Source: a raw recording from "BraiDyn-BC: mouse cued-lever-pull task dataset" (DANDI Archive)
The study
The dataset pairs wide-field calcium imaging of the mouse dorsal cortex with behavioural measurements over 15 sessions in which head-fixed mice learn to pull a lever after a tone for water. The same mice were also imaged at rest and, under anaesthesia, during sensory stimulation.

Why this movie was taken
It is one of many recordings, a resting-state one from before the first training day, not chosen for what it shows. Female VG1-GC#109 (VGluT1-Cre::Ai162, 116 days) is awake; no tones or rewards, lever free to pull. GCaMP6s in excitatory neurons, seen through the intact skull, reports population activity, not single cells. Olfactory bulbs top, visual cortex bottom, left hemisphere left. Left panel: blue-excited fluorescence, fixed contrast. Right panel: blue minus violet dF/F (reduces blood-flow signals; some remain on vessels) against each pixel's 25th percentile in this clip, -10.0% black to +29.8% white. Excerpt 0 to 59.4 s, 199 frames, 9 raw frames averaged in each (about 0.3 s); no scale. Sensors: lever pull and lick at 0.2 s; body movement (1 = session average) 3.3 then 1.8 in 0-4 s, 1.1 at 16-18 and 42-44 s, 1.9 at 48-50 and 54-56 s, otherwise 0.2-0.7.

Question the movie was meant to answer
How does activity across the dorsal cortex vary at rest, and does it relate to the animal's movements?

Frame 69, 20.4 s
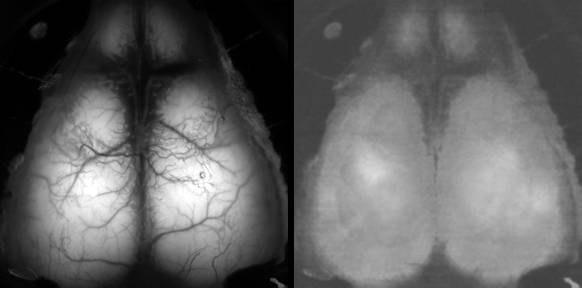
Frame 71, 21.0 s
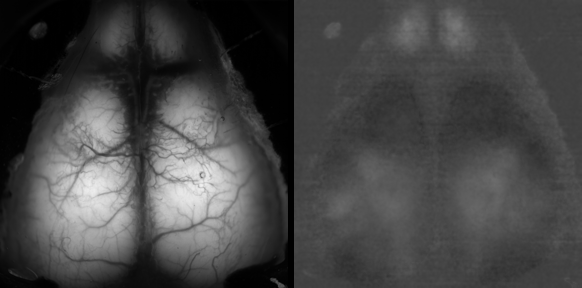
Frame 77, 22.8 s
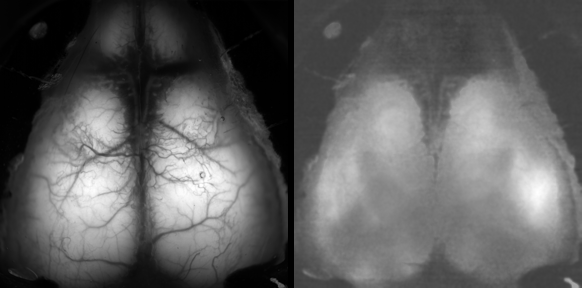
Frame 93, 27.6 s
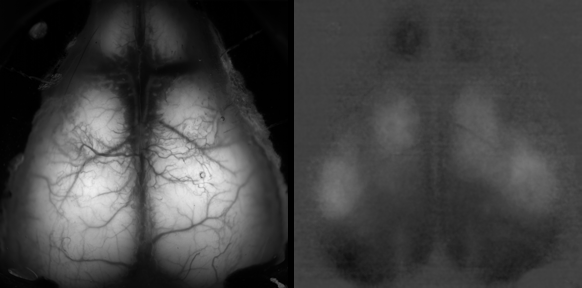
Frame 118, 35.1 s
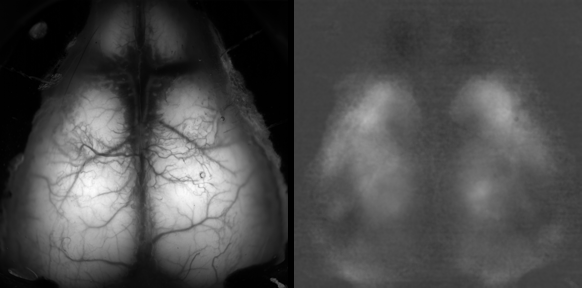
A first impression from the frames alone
The olfactory bulbs go quiet, even slightly below baseline, while the whisker-type network surges. At 25.2, 27.0, 28.8 and 35.1 s the bulbs look darker than the neutral material around them while barrel and/or frontal cortex is bright. During part of this stretch a dimmed violet light lifts every area, so the true bulb level is lower still. At 4.8 and 54.3 s the reverse holds: bulbs very bright, whisker-type network nearly silent. In rodents exploratory whisking and sniffing are usually coupled. A bulb that falls during putative whisking therefore challenges either the whisking reading of the surges or the sniffing reading of the bulb signal. Inference: the surges could be internally generated or low-arousal events with slow breathing, or whisking without sniffing. Some later surges (37.2, 57.6 s) coincide with mild bulb elevation, partly from light at 37.2 s, so the opposition is not strict.

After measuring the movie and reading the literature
Mouse smell centres are quiet during stillness
In all six one-minute recordings examined (four mice) the olfactory bulbs were brighter when the body moved and dimmer when it was still, and in one of the six the frontal and whisker-type cortex happened to be busiest during stillness, so there the two looked opposed without being locked event by event.

The tests that would name the mechanism, nasal airflow and whisker or pupil video, could not be run. What follows is about movement-linked state, with breathing only inferred.

The first reader saw the olfactory bulbs go dark while frontal and whisker-type cortex surged. The darkness is real: in frames 85-118 both bulbs average about -1% against about +6% elsewhere, and uncorrected blue fluorescence shows the same. 'Below baseline' should be dropped, because baseline is the clip's own 25th percentile. The claimed converse, a nearly silent cortex when the bulbs are bright, is not confirmed: at those times the network is at its median.

Bulb and surges are not locked together. Smoothed over two seconds they oppose (r=-0.85); the fast remainder does not (-0.01), and surge peaks are no commoner at low bulb level. The firm result is that the bulb rises with body movement in 6 of 6 movies from 4 mice, with no circular shift doing as well. Removing movement takes the main opposition from -0.59 to -0.09. Opposition in both signals appears in 1 of 6 movies. In three others the network rises with movement, and in two it is unclear, so the cortical half is particular to this clip.

Several measurements go against a pure movement account. In the main clip's 19 still bins the correlation is -0.33 (p=0.17) corrected and -0.47 (p=0.045) blue, though it shrinks to +0.06 and -0.18 once residual movement is removed. One other resting movie is negative in corrected signal only; another keeps a positive bulb-network relation after movement is removed. Pooled still bins do not differ from zero. Seventy-one pooled surges also show a small bulb dip before and rise after the peak, clear in moving bins and weak in still ones.

Processing matters in limited ways. The percentile baseline creates the sub-zero values. Violet light change inflates the bulb at 37.2 s, but not the dip. Averaging nine frames into 0.3 s, with a slow indicator, hides individual breaths. A one-minute excerpt of a longer recording holds only a few slow cycles, so the single-clip opposition could be chance alignment of two state changes. Movement-linked blood flow or brain motion is not wholly excluded.

The source paper, the nearest known result, already reports bulb activity matching pupil dilation in one task session. Arousal hyperpolarises barrel cortex in wide-field voltage imaging, and bulb activity follows sniffing. Little is left as new: the movement link in resting clips, and one clip's slow opposition. Since whisking was never shown, the whisking-sniffing conflict does not arise from these data.

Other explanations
1. Active suppression of the bulb with each cortical surge. AGAINST: fast r about 0 in main, within-window r +0.19/-0.03, no opposition in 5 of 5 other movies in both signals; pooled still-bin r -0.19 corrected (z=-1.26) and -0.12 blue (z=-0.84). FOR: 71 pooled surges show a bulb dip 0.6-0.9 s before the peak (-0.37 SD) and a rise 0.3-0.6 s after (+0.25 SD). The dip-and-rise is clear in moving bins (n=47) and weak in still bins (n=24; -0.24 SD at -0.6 s, p=0.03 at one of 17 lags, no rebound). About 6%.

2. Whisking without sniffing, or slow breathing during whisking. Not testable: no whisker or airflow data. Whisking and sniffing are commonly phase locked (PMC4887653, abstract only). Nothing here shows that the surges are whisking. About 6%.

3. Light change or violet subtraction. AGAINST: dip present in uncorrected blue. It can inflate the 37.2 s bulb elevation. About 2%.

4. Baseline choice. Explains 'slightly below zero' fully, but cannot create the roughly 7% difference from other frames. True of the wording only.

5. Slow blood-flow, bleaching or brain-motion change tied to movement. AGAINST bleaching: bulb returns to about +20% at 54 s. Hemodynamics or brain motion accompanying movement cannot be wholly excluded, although blue and corrected traces agree. About 6%.

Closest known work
NEAREST: PMC12307678 (opened, passages). Same dataset; bulb matches pupil dilation in one task session. Differs: task rather than rest; no opposition to a cortical network described. Left as new: only the bulb-movement link in these resting clips and one clip with a slow bulb-versus-frontal/barrel opposition.

PMC5883328 (opened, passages): wide-field voltage imaging in mice; running/arousal hyperpolarises barrel cortex while auditory cortex and V1 depolarise then hyperpolarise. Same: barrel signal lower when active, as in our main movie only. Differs: no olfactory bulb in the passages read; running; voltage indicator.

PMC3610170 (opened, passages): calcium imaging of mitral/tufted cells in awake mice; activity depends on sniff timing, and a figure legend says each sniff produces a small response in all glomeruli without odour. Same: a possible mechanism. Differs: odour experiments, no cortex.

PMC7378796 (opened, passages): airflow is thought to drive bulb input even without odours; inhalation-locked mitral and tufted activity without odour in awake mice. Differs: no cortex.

PMC4887653 (not opened, abstract only): exploratory whisking is phase locked to sniffing; the premise of the finding.

PMC8253780 (not opened, abstract only): interhemispheric barrel correlations are stronger in quiet wakefulness than in whisking.

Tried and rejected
- Light or subtraction artefact: rejected for the main effect with blue-only traces and off-brain controls.
- Surge-triggered bulb suppression: circular-shift test per movie, pooled, split by movement with gap and non-brain controls. A small dip-then-rise exists but is clear only in moving bins. Gap and lateral regions carry cortical signal at zero lag, so they are imperfect controls and the gap-regressed version over-subtracts. Exploratory; not pursued.
- Still-bin test, run on request: permutation per movie and pooled. Pooled null; one nominal p=0.045 in main blue. Permutation ignores autocorrelation, so these p values are optimistic.
- Positive control: the same correlation measure finds the bulb-movement link in 6 of 6 movies.
- Surge rhythm at 18-45 s: no clear periodic peak.
- Regions were drawn by hand from variance maps, not from an atlas.

